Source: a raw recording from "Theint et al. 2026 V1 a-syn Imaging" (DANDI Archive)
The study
Lewy body dementias involve alpha-synuclein aggregates in cortical neurons and impaired visual perception. Thy1-jRGECO1a mice were injected in primary visual cortex (V1) with alpha-synuclein pre-formed fibrils, which seed aggregates, or a control solution, then imaged awake through a cranial window over the following months.

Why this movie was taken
One of many recordings collected to compare spontaneous and visually evoked activity. This awake, head-fixed mouse faced a black screen 4 months after injection; the file does not say which injection it got. Two-photon imaging of upper-layer V1; the red calcium indicator jRGECO1a brightens in neurons and their processes when they fire. Aggregates are not reported. Left: fluorescence, fixed contrast. Right: same field, rise above each pixel's 30th percentile in this clip (black 0%, white +70%), smoothed, dim pixels damped; faint flickering grain is photon noise. Pixels 1.1 µm. The clip is 59.6 s (150 frames, about 0.4 s apart, each averaging 4 raw frames at 10 Hz), an excerpt from late in a 3000-frame recording. Frames were rigidly aligned (shifts up to 8 raw pixels); motion in depth remains and bleaching is uncorrected. The view may be rotated or mirrored.

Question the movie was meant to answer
Which neurons or processes are spontaneously active without visual stimulation, and when, where and how often?

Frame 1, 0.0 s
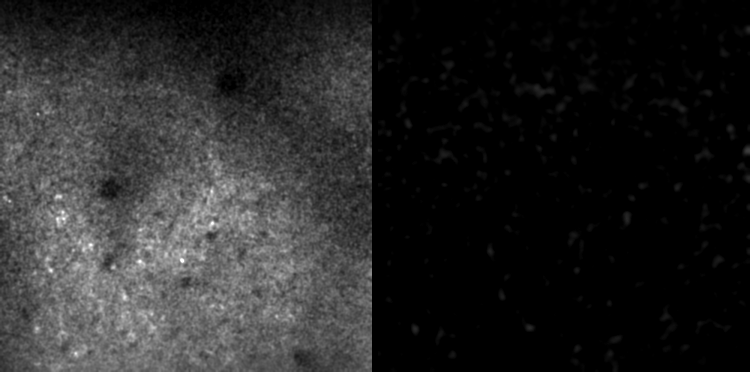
This is upper-layer visual cortex in an awake mouse facing a dark screen, where pyramidal neurons keep firing on recurrent, thalamic and state-dependent input even without an image to process. When a Thy1-jRGECO1a neuron spikes, calcium enters through voltage-gated channels, binds the indicator and brightens it within a fraction of a second; the signal fades as pumps clear the calcium. In V1 of anaesthetized Thy1-jRGECO1a mice it halves in about 0.1–0.2 s (PMC6181368), so a short burst should mostly vanish within one or two of the 0.4 s samples, and a cell that stays bright longer has probably kept spiking. Single spikes blur together at this rate, and bursts are the likeliest events to stand out. The experiment asks which cells and processes fire spontaneously. In the wider study, seeded alpha-synuclein may alter that activity, but this animal's injection is unknown.

The labelled tissue is mostly a fine-grained neuropil of dendrites and axons, with few cell bodies clearly resolved. Dark round gaps are probably blood vessels in cross-section or unlabelled somata, and the broad dim band along one side may lie beneath a surface vessel that absorbs light. Small bright puncta are already bright without a matching rise, so they could be indicator stored in lysosomes, as known for jRGECO1a (PMC4846379), or bright processes; they are not evidence of aggregates.

At this moment the network looks quiet: the rise map holds only weak, scattered flecks that photon noise could explain, with no convincing calcium transient.

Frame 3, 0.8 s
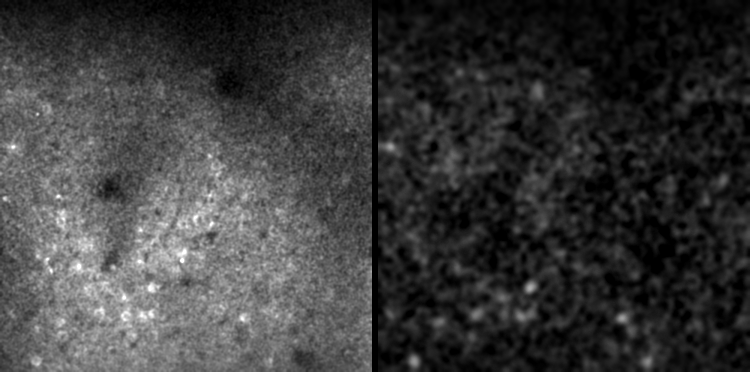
A small group of neurons now fires out of the quiet background, without any visual stimulus. By 0.4 s, four neighbouring cell bodies, three in a row and one beside them, brighten together, along with a few scattered cells. Some look like rings, as expected for jRGECO1a filling cytoplasm around a darker nucleus, so they are somata; few were distinguishable earlier because silent cells barely outshine the neuropil. The abrupt rise fits calcium entry during spike bursts, and the near-simultaneity probably reflects shared local or long-range input, though 0.4 s sampling cannot order the cells.

By 0.8 s the row is fading while its neighbour stays bright, and other somata rise farther away, so the active set is changing. The neuropil has brightened broadly too, most of it already by 0.4 s together with the first cluster, as summed activity in many dendrites and axons would predict. The vessel gap changes shape and small dark holes fade, but the steady puncta stay as bright as before, so a depth shift probably explains little of this rise.

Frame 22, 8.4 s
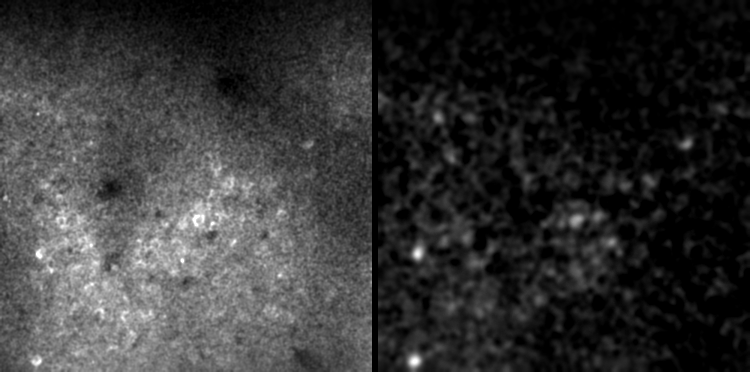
The network stays spontaneously active through sparse bursts that pass among changing cells, separated by partial lulls such as the one near 3.2 s. Members of the first row now fire separately: one brightens by itself from 2.0 to 2.8 s, too long for a single short burst, and another fires at 3.6 s and strongly again around 4.8 s, when the first rises only weakly. Its cells therefore do not always fire as a matched set, as expected if shared input and each cell's own excitability both count. Different neurons nearer the centre then fire strongly around 6.0 and 7.2 s. A touching pair also lights up by 7.2 s; by 8.4 s one partner remains bright while the other has faded, so they probably stopped spiking at different times.

At 8.4 s, a ring-shaped soma beside the central cell of 7.2 s is moderately active, as it seemed to be near 2.0 s, and a cell active at 0.8 s is bright again. Such repeats suggest that some neurons are favoured. The steady puncta dim at 7.2 s, so the tissue probably moved then and part of that background rise is suspect, but these compact, separately timed rises are hard to explain by motion.

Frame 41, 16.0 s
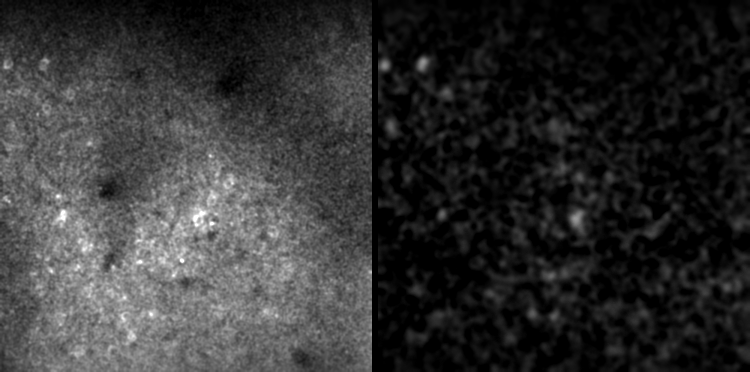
V1 keeps producing brief spontaneous bursts, and the active neurons keep changing. Of the two brightest cells at 8.4 s, one is silent by 9.6 s and the other only weakly raised after dropping out, when other somata fire. At 10.0 s a cell close to the 7.2 s touching pair becomes the strongest, and it fades over several samples as its spiking tapers. At 10.8 s the central neuron of 7.2 s is active again beside the ring-shaped soma, while different cells rise elsewhere. Four or more well-separated neurons are bright at 13.6 s; by 14.0 s nearly all have faded and the neuropil has dropped with them, in line with short spike bursts followed by calcium clearance.

Between these bouts, at 11.6 to 12.0 s, cell transients nearly vanish and the background falls almost everywhere by about a tenth. The steady puncta, which should dim with illumination or focus, hold at 11.6 s and slip only a little at 12.0 s. A pause in shared input that quiets somata and neuropil together is therefore the likelier reading, though not proven.

By 16.0 s the central ring-shaped neuron is active again, after a weaker rise at 14.8 s. A cell at the field edge seen at 13.6 s is also bright again, now with a neighbour. Recurrence in these cells strengthens the case that some neurons are favoured, probably through stronger input or higher excitability.

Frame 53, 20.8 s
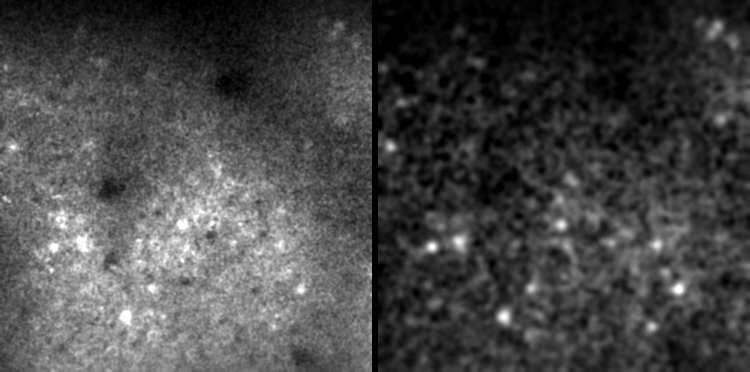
V1 now moves from a lull into the broadest co-activation noted so far. The central ring-shaped neuron has faded by 16.8 s, leaving only isolated cells active. At 18.4 s the background is again dim nearly everywhere, yet one neuron near the field edge is rising, so spiking has not stopped completely.

That edge cell is still active at 19.2 s, when several separated neurons join it. This bout has largely faded by 20.0 s, with only a couple of other cells bright. At 20.8 s about ten widely spaced somata are bright, including the edge cell and a member of the first row, while most others are newly recruited. Such scatter suggests a shared drive, perhaps an arousal change or movement, that recruits whichever cells are near threshold.

The neuropil rises with them to its highest level so far, as summed dendritic and axonal activity would predict. The vessel gaps change shape and somata look more solid, but the steady puncta keep their brightness, so refocusing probably adds little to this rise.

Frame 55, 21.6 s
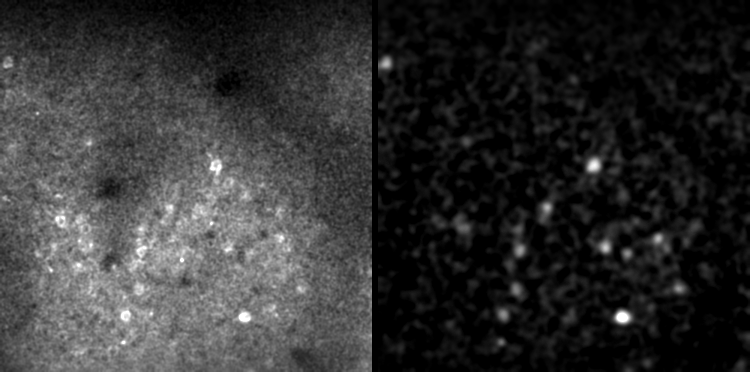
The broad bout first recruits more cells, then breaks up into a smaller, changing set. More somata stand out at 21.2 s than at 20.8 s, roughly twenty, before the number drops by 21.6 s. Many of the cells bright at 20.8 s fade, including a neighbouring pair that has dropped out by 21.6 s. A distant soma dims stepwise across 21.2 and 21.6 s, more slowly than calcium clearance alone would allow, so its spiking probably tapered off. Meanwhile, a neuron last seen weakly active at 0.8 s rises abruptly at 21.2 s and becomes the brightest at 21.6 s, so its spiking probably continued or its burst was large. Another ring-shaped soma becomes strongly active only at 21.6 s, when the population signal is already falling. Late recruitment like this argues against one shared pulse driving every cell, and may instead reflect local recurrent input or each cell's own inputs.

The neuropil stays raised at 21.2 s, then falls nearly everywhere by 21.6 s, probably because summed dendritic and axonal activity drops. The steady puncta do not change, so the sharper look of the rings against the dimmer background need not mean a change of focus.

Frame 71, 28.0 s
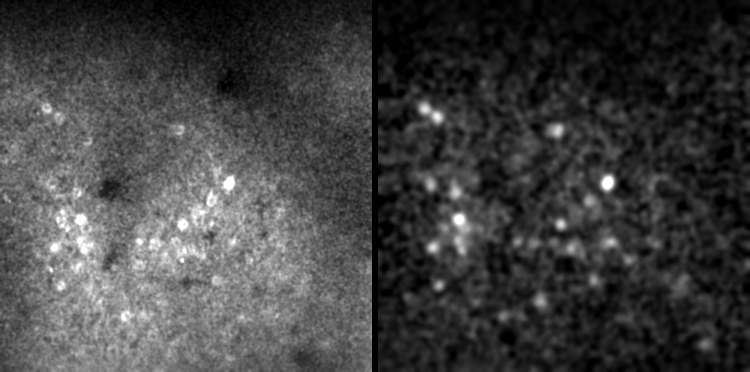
V1 passes from the end of the earlier bout through a deep lull into two broad bouts in quick succession, again without a stimulus. The brightest neuron of 21.6 s has returned close to baseline by 22.8 s, so its spiking probably stopped. Only a few other cells are active at 22.8 and 23.6 s. By 24.8 s, soma and neuropil signals are low almost everywhere, and they stay low through 25.6 s while the steady puncta keep their brightness, as if shared excitatory drive had weakened.

From 26.4 s the neuropil rises, and by 26.8 s a central cluster fires strongly, with weaker cells beside the vessel gap. This bout does not persist: the neuropil falls back at 27.2 and 27.6 s, until little but two distant cells is strongly active. At 28.0 s a second bout starts within one sample. A central neuron that had nearly fallen silent fires again, a near neighbour stays out, a cell beside the vessel becomes strong, and the brightest soma and a distant neighbouring pair are newly recruited. Shared excitation therefore probably returned in two pulses about a second apart, perhaps arousal-linked, with local inputs selecting different cells each time. Focus shifts hardly explain these opposite changes.

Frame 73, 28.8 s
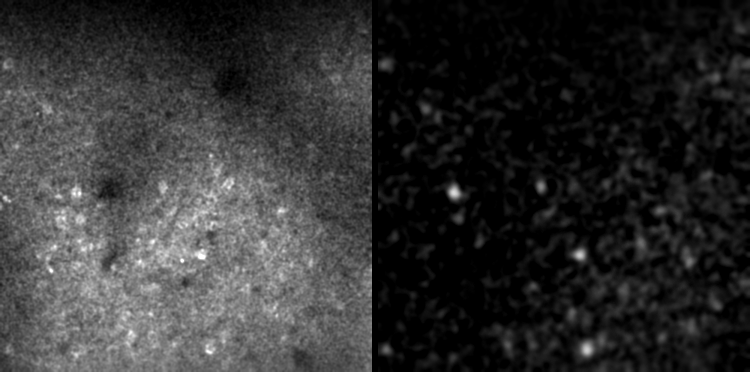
The second bout collapses within about 0.8 s into a few active neurons, probably because shared excitation weakens and calcium is cleared. At 28.4 s many of the somata bright at 28.0 s have faded, including the strong cell beside the vessel, and the distant pair has dimmed, although the neuropil is still raised. The brightest soma stays strong, and an edge neuron quiet since about 21.6 s fires briefly, so cells leave and join separately.

By 28.8 s the neuropil has fallen and the brightest soma has dropped to about a third of its peak and now looks like a faint ring. That is what the fast decay of jRGECO1a predicts once spiking stops, and the steady puncta have not dimmed, so no loss of focus is needed. A cell near the vessel that was already active during the bout reaches its peak only now, and a central soma and a ring-shaped one farther away become active. Local inputs or intrinsic excitability could drive such late firing after the shared bout.

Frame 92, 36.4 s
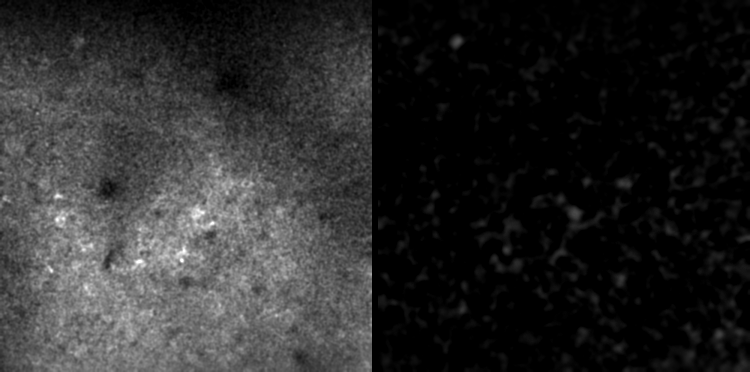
V1 shifts from population bouts to activity dominated by one neuron, then reaches another lull. By 30.0 s the cells bright at 28.8 s have faded and the central neuron already active at 7.2 and 10.8 s fires strongly while the rest of the field is mostly quiet. It stays bright through 31.2 s, far longer than one short burst would last, so it probably kept spiking; it is silent at 32.4 s and fires again at 32.8 s. Firing this isolated favours that cell's own inputs or excitability over a shared drive.

At 32.8 s, a ring-shaped soma farther from the vessel gap joins it. By 34.0 s both have faded, and a local group of about five ring-shaped somata rises modestly, with a separate cell near the field edge. The group includes members of the cluster that fired at 0.4 s. Shared local input could recruit it, but the neuropil around it rises too, so focus may contribute. Other somata are bright at 35.2 s. By 36.4 s, somata and neuropil have dimmed nearly everywhere, leaving one weak distant cell; withdrawn input or a depth shift could explain this.

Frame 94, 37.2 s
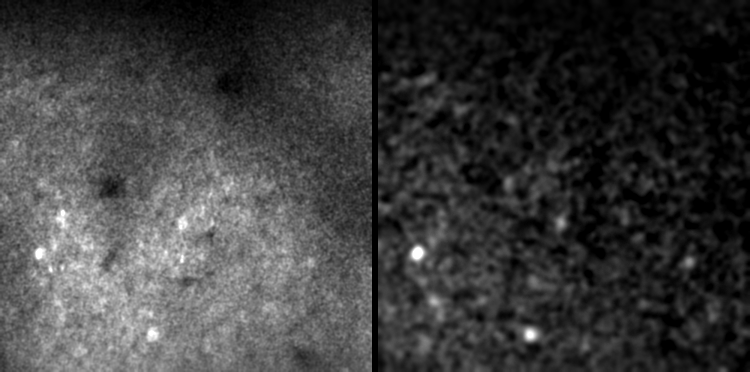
V1 leaves the lull through two widely separated neurons that start firing within the same 0.4 s sample, rather than through a broad bout. At 36.8 s, one soma near the field edge and a ring-shaped one farther along rise from near baseline, while the weak distant cell of 36.4 s fades. Both are brighter still at 37.2 s. Because jRGECO1a rises within a fraction of a second, this stepwise climb suggests that their spiking continued or intensified across both samples. Their shared onset could reflect common long-range input, but one coincidence cannot show that they are coupled.

By 37.2 s a few other cells rise weakly and the neuropil brightens broadly, perhaps as shared excitation returns. However, the ring now looks solid, and the steady puncta have lost about a quarter of their brightness since 36.8 s, so the tissue probably moved and the later background rise is uncertain. The two compact transients grew while focus was getting worse, which makes them the firmer evidence of spontaneous firing.

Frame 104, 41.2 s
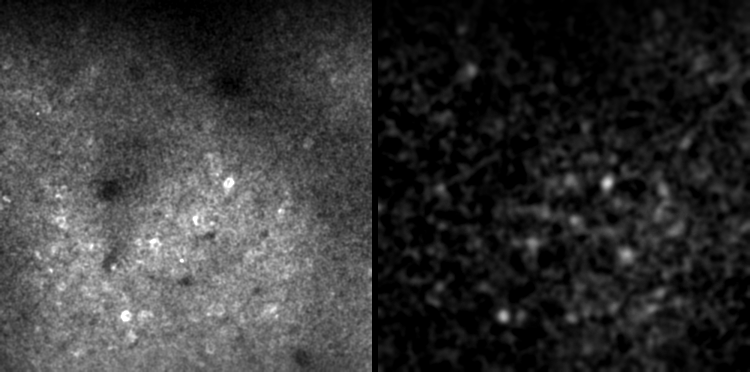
Two neurons keep firing while others join, then V1 enters another moderately broad bout with shifting membership. The ring-shaped soma that began at 36.8 s halves at 37.6 s, then is strong again from 38.0 to 38.8 s, too long and too uneven for one brief burst, so it probably fired repeatedly. Its edge partner falls by 38.0 s and partly recovers at 38.4 s, while the central neuron of 30.0 s peaks at 38.0 s, so their shared onset did not lock their later activity. A cell next to the edge partner fires at 38.8 s, just as that partner drops out.

By 40.0 s the original pair is near baseline, the neuropil is raised, and a soma beyond the vessel gap that had fired before, near 5.2 and 9.6 s, fires strongly, with an adjacent cell joining at 40.4 s. At 40.8 s both have faded and about six separated somata are bright at once, the strongest being a member of the first row. By 41.2 s most have dimmed, and another soma, the brightest at 28.0 s, leads. In that row, one cell leads at 40.0 s and its neighbour at 40.8 to 41.2 s, suggesting separate inputs or excitability within a shared bout.

Faint thin lines in the rise map at 41.2 s may be active dendrites or axons, but a depth shift could bring such processes into focus.

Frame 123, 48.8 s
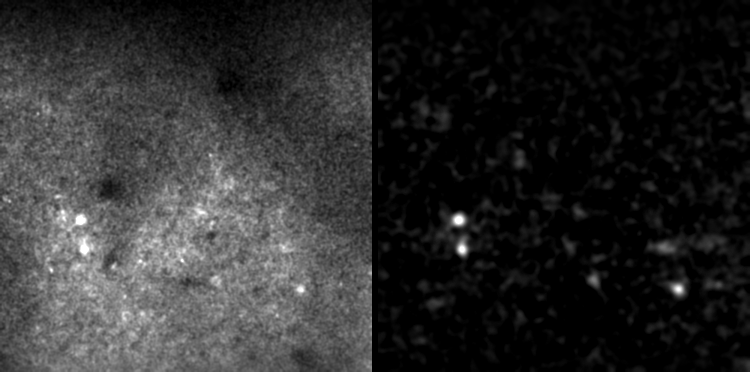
V1 slips from modest, scattered activity into a lull, then three neurons fire strongly while the surrounding network stays quiet. The brightest soma of 41.2 s has faded by 42.4 s, but a ring-shaped cell that was active at 41.2 s and weak at 42.4 s is bright again from 43.6 to 44.4 s, so it probably fired again for about a second. A close neighbour and a central soma join it amid raised neuropil. By 44.8 s the ring-shaped cell has faded; its neighbour, which had dropped out at 44.4 s, fires once more, so the two spike separately. Only weak cells remain at 46.4 s, a few isolated somata fire near 47.2 s, and almost none are active at 47.6 s.

At 48.8 s, two neighbouring somata beside the vessel gap and a third cell far across the field are strongly active, with little neuropil rise. One of the neighbours had already fired near 46.8 s and at 48.4 s, before its partner. The far cell also led at 20.8 s and fired again near 27.6 s. Large compact signals against a dim background point to bursts in these cells rather than a broad excitation or focus shift. The neighbours may share local input, but one co-activation cannot establish that.

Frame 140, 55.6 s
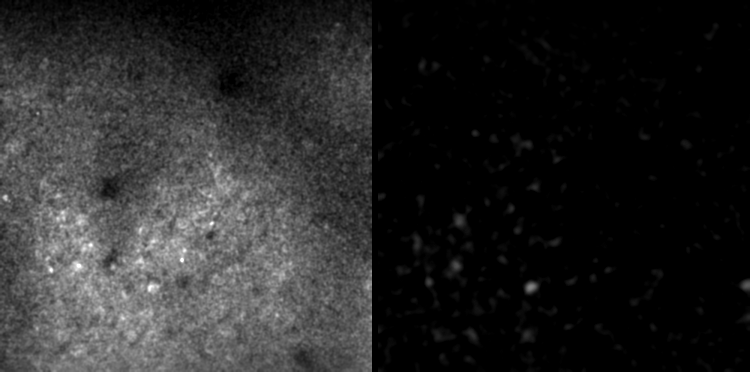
V1 moves from sparse bursts into its deepest lull so far, then restarts through a few cells. The pair from 48.8 s is still raised at 49.2 s and has faded by 49.6 s, as has its distant partner, when a soma right beside it fires strongly with a few scattered cells; by 50.0 s activity passes to another neighbour. This local hand-over probably reflects separate synaptic drives or excitability, so the pair does not define a fixed ensemble. By 51.2 s another distant set is active, including a ring-shaped soma that holds from 50.8 to 51.6 s and a member of the first row, and it has mostly faded by 52.0 s.

At 52.8 to 53.2 s soma and neuropil signals are both low almost everywhere, about a tenth below their usual level. The steady puncta keep their brightness, which dimmer light or lost focus would not allow, so shared excitation was probably withdrawn. At 54.4 s one compact soma, near the ring active at 51.2 s, rises. Around 55.2 s an isolated neuron beyond the vessel gap fires very strongly while the neuropil stays low, a clear sign that individual neurons still fire when population activity is weak. By 55.6 s both have faded, and a soma below the vessel gap and a cell at the field edge are active. One member of the 48.8 s pair may be weakly active again.

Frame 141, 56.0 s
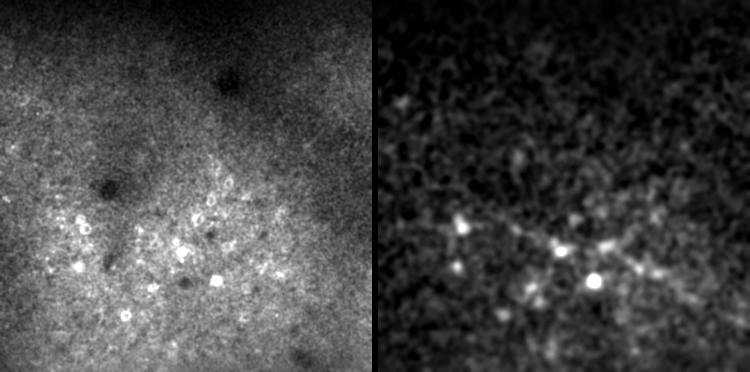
V1 leaves the lull abruptly: within one 0.4 s sample, several neurons fire and the neuropil rises with them, the largest jump of the recording so far. A compact soma below the centre goes from near baseline to the strongest signal, and a central soma also brightens sharply, both fast enough for calcium entry during spike bursts. Beside the vessel gap, a weakly active cell becomes strong and the soma that led at 55.6 s keeps firing, while the edge cell fades. Such uneven changes suggest that returning shared excitation adds to separate local inputs.

Beaded, roughly straight segments now run obliquely past the central soma toward the far edge. They could be one active dendrite or axon, or several processes and small somata that happen to line up; their origin is not visible. Some of the beads fired separately earlier, one strongly at 49.6 s, which favours aligned cells at least for those. Many ring-shaped somata also stand out more as the neuropil rises, but the steady puncta keep their brightness, so refocusing probably adds little. The strongest soma is the firmest evidence of firing, because it far outshines the other cells.

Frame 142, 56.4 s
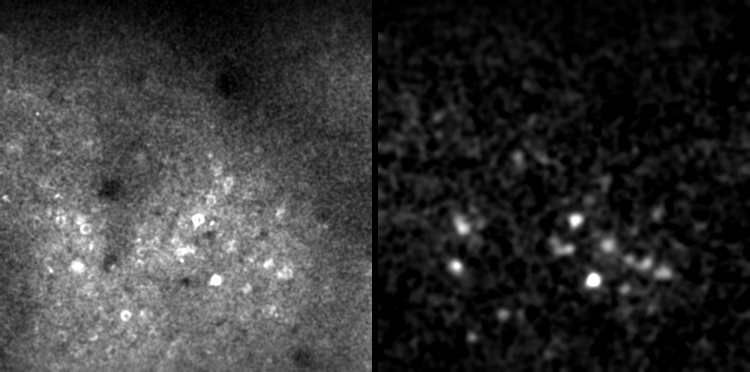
The shared part of the bout collapses first: the neuropil falls by more than half of its rise within one sample, while about as many somata still stand out as before. The compact soma below the centre stays strongest and climbs further, so its spiking continued, and a ring-shaped central neuron that was only weakly active rises sharply. That rise runs against the falling neuropil, which makes it firm evidence of new spiking, again late in a bout and so probably driven by the cell's own inputs. A soma near the vessel gap also keeps climbing, whereas the cell below the gap that led at 55.6 s has now stopped.

The central soma that flared at 56.0 s drops to a modest, irregular patch. Much of that fall is the neuropil dimming around it, and the rest is within what jRGECO1a's fast decay predicts; the steady puncta have not dimmed, so no depth shift is needed. Most of the thin links of the oblique line fade too, leaving separate compact spots, some matching small somata, although a short bridge between two of them persists. This favours several aligned cells for most of the line, though a process contributing to part of it remains possible.

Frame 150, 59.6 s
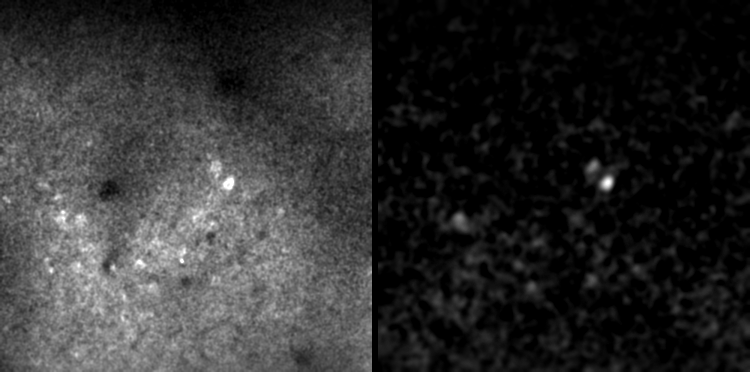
V1 ends the clip by dropping from the bout into another lull, then restarting through single neurons. At 56.8 s only the compact soma and the central ring-shaped neuron stay raised, both weaker, and by 57.6 s almost no cell stands out. The fall at 56.8 s takes the whole field to its dimmest point within one sample, yet the steady puncta keep their brightness. Dimmer light or lost focus is therefore unlikely, and with jRGECO1a halving in 0.1–0.2 s, a sudden stop in spiking plus calcium clearance is enough to explain it.

At 58.0 s the ring-shaped soma of 51.2 s, near the far end of the oblique line, fires as the neuropil returns, and it brightens further at 58.4 s. By 59.2 s it has faded, and the neuron that was brightest at 28.0 s and 41.2 s fires strongly once more. It persists at 59.6 s while the background hardly rises, as an adjacent cell, the late-firing ring of 21.6 s, joins weakly. A member of the 48.8 s pair beside the vessel gap is modestly raised again. Local input could link the neighbours, but their staggered onset suggests different drive or thresholds. Their return in different company suggests that some neurons are recruited repeatedly without fixed partners.

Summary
Awake V1 without a stimulus produces sparse, changing spike bursts. Recurrent, long-range and state-dependent input brings neurons to threshold; spiking admits calcium, jRGECO1a brightens, and clearance dims it quickly, with a half-decay of 0.1–0.2 s in anaesthetized Thy1-jRGECO1a mice (PMC6181368), so cells bright for a second or more probably kept spiking. Firing began with a local cluster at 0.4 s, then passed among scattered cells through 16 s. A broad bout began at 20.8 s and widened to about twenty somata at 21.2 s; two more followed at 26.4–26.8 and 28.0–28.4 s, split by a partial lull at 27.6 s. A moderate bout ran from 39.6 to 40.8 s, and a sharp one rose at 56.0 s. Elsewhere, single cells or small groups dominated: a central soma at 30.0–31.2 s, a ring-shaped cell at 36.8–38.8 s, two neighbours with a distant cell at 48.8 s, and an isolated cell at 55.2 s. Soma and neuropil signals fell together in lulls near 11.6, 18.0, 22.0, 24.8, 53.2 and 57.6 s. In these, steady bright puncta kept their brightness, so shared excitation probably waxes and wanes; the tissue did move near 7.2, 9.2 and 37.2 s.

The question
The movie answers this partly. Scattered cell bodies are clearly active without a visual stimulus, both near the vessel gaps and far from them, in brief bursts or runs of a few seconds. About 100 soma-sized spots had strong transients during the minute, and more than half of these did so in two or more separate episodes; the strong transients usually numbered between none and ten at a time. Their onsets bunch together in time more than shuffled timing would produce, and more cells fire when the neuropil is bright. True spike rates cannot be given: touching cells may be merged, weak events blend with noise, and 0.4 s sampling blurs bursts. Activity in processes is uncertain, because the beaded line at 56.0 s is at least partly aligned cells that also fire separately. The movie cannot show an effect of alpha-synuclein.

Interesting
1. Some neurons recur with different partners. The central soma fires near 7, 10, 27, 30 and 38 s; another is strong at 19.2, 28.0, 41.2 and 59.2 s; the distant cell of 48.8 s also fires at 20.8 and 27.6 s. This could mean higher excitability or flexible membership of ensembles. Confidence in recurrence is high, but that these cells are truly favoured only moderate: moderate transients repeat more unevenly than equal firing rates predict, whereas the strongest do not. In other awake mice, V1 ensembles have a stable core and changing members (PMC8376248). Trace every soma across all 3000 frames.

2. Some neurons fire strongly as a bout collapses (21.6, 28.8, 56.4 s). Local recurrent input, disinhibition or intrinsic bursting could cause this. Confidence in the late firing is moderate to high, because the steady puncta show no loss of focus then, and low for any mechanism. Test for repeated lag with faster imaging, then use targeted electrophysiology.

3. Soma and neuropil signals fall together in lulls, by about a tenth of the brightness, while steady puncta do not dim. Lulls of similar size without puncta dimming occur in two other recordings of this mouse, including one with less movement. Elsewhere, V1 neuropil is coherent over at least 200 µm (PMC5519560), so withdrawn shared input fits. Confidence in the dimming is high, in a neural cause moderate, in arousal as its source low. Record pupil, locomotion and local field potential alongside a calcium-insensitive fluorophore and volumetric imaging.

